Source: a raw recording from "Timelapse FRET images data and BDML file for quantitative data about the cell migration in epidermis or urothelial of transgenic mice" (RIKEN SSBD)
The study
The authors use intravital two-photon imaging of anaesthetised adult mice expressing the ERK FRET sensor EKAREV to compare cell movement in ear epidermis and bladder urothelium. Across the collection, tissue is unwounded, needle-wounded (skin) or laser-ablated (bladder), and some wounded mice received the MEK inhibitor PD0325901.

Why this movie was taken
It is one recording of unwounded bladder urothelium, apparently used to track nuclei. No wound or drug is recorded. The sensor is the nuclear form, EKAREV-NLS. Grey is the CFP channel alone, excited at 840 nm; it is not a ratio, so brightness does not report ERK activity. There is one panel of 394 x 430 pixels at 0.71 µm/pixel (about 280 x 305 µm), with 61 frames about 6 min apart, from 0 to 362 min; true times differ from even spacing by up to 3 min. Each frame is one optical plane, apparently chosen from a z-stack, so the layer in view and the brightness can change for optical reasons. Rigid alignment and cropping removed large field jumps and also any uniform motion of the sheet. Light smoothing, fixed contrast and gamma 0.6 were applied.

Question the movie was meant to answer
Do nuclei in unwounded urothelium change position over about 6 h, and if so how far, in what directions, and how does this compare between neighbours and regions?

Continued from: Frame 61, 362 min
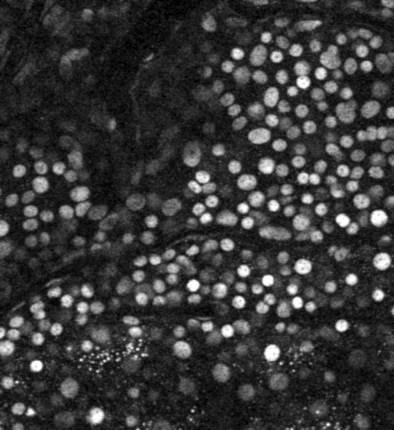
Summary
The urothelium holds its cells in a stratified sheet over lamina propria, so wall stretch carries neighbouring nuclei together. From 0 to 72 min it stretched: spacing grew by roughly 11% along one axis and about 5% across it, mostly by 42 min. Two slender nuclei in the lower fold separated by a further 8%, so the lamina propria stretched too. Bladder filling, unfolding or relaxation of the mounted tissue could cause this. Length then held to about 205 min and was slowly given back, by 2 to 3% by 253 min and more later, ending only about 1 to 3% above its starting value; about 4% of the crosswise gain remained.

On top of this, the field skewed and changed length by 1 to 5% from frame to frame, most strongly at 302 to 338 min. These swings varied mainly across the scan lines, were alike on both sides, passed smoothly through the folds and usually reversed in the next frame. Drift during scanning [as described for raster imaging, PMC6201912] is probably their main cause, and wall flexing is unproven.

Beneath the shared motion, neighbours kept their order but slowly shifted past one another. From 163 min a bright, shape-changing body moved through the lower left epithelium, probably a leukocyte. The sampled plane alternated between superficial cells with granules and deeper nuclei beside lamina propria ridges, which accounts for most nuclei that appeared or vanished. The drop in brightness at 157 min was an acquisition change. I saw no evident division or clear cell loss.

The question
Partly answered. Nuclei do change position. The largest lasting shifts, about 6 to 9 µm outward in the upper half and 4 to 9 µm below by 42 min, continued by 2 to 6 µm near the edges to 72 min. Later swings of 1 to 5 µm, and 5 to 8 µm near the upper edge at 302 min, were shared and mostly reversed; their opposite directions above and below the folds, and the still zone between, partly reflect alignment and scanning. Relative to its own neighbours a typical nucleus moved about 1.4 µm in 48 min, 2.2 µm in 96 min and 3.1 µm in 3 h, against about 0.7 µm of measurement error, with little lasting direction. Epithelium beside the lower fold stayed within a few µm of the lamina propria nuclei. I see no sustained directed migration of urothelial cells, but alignment hides whole-sheet travel, and single planes at changing depth could distort slow movement.

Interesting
1. A bright body near the lower left margin moved about 20 µm in roughly half an hour (169 to 205 min), drew out into a ribbon at least 18 µm long at 211 min, and kept changing outline in one place from 296 to 362 min. It may be a leukocyte passing between epithelial cells; in infected mouse bladders macrophages enter the urothelium [PMC7312419], but nothing here shows infection. I am confident it moves and reshapes, less that it is one cell throughout, and unsure of its type. A CD45 reporter with macrophage, neutrophil and T-cell markers, and emission spectra, would decide.

2. Neighbours slide past one another by about 3 µm in 3 h without a wound. This may be slow crawling, layers sliding or uneven strain. I am fairly confident of the size, less of the cause, because depth changes between frames. Full z-stacks with membrane labels, tracked in three dimensions, would separate them; a second scan direction would remove the skew.

3. Granules repeatedly returned as large nuclei beneath them dimmed (284, 314, 362 min). They may be lysosomes in umbrella cells, to which internalised apical membrane is sent [PMC5993304], lying above their own nucleus or above polyploid intermediate cells. Their order in depth is fairly secure; identities are not. Uroplakin, keratin, LAMP1 and membrane labels with DNA content would test this.

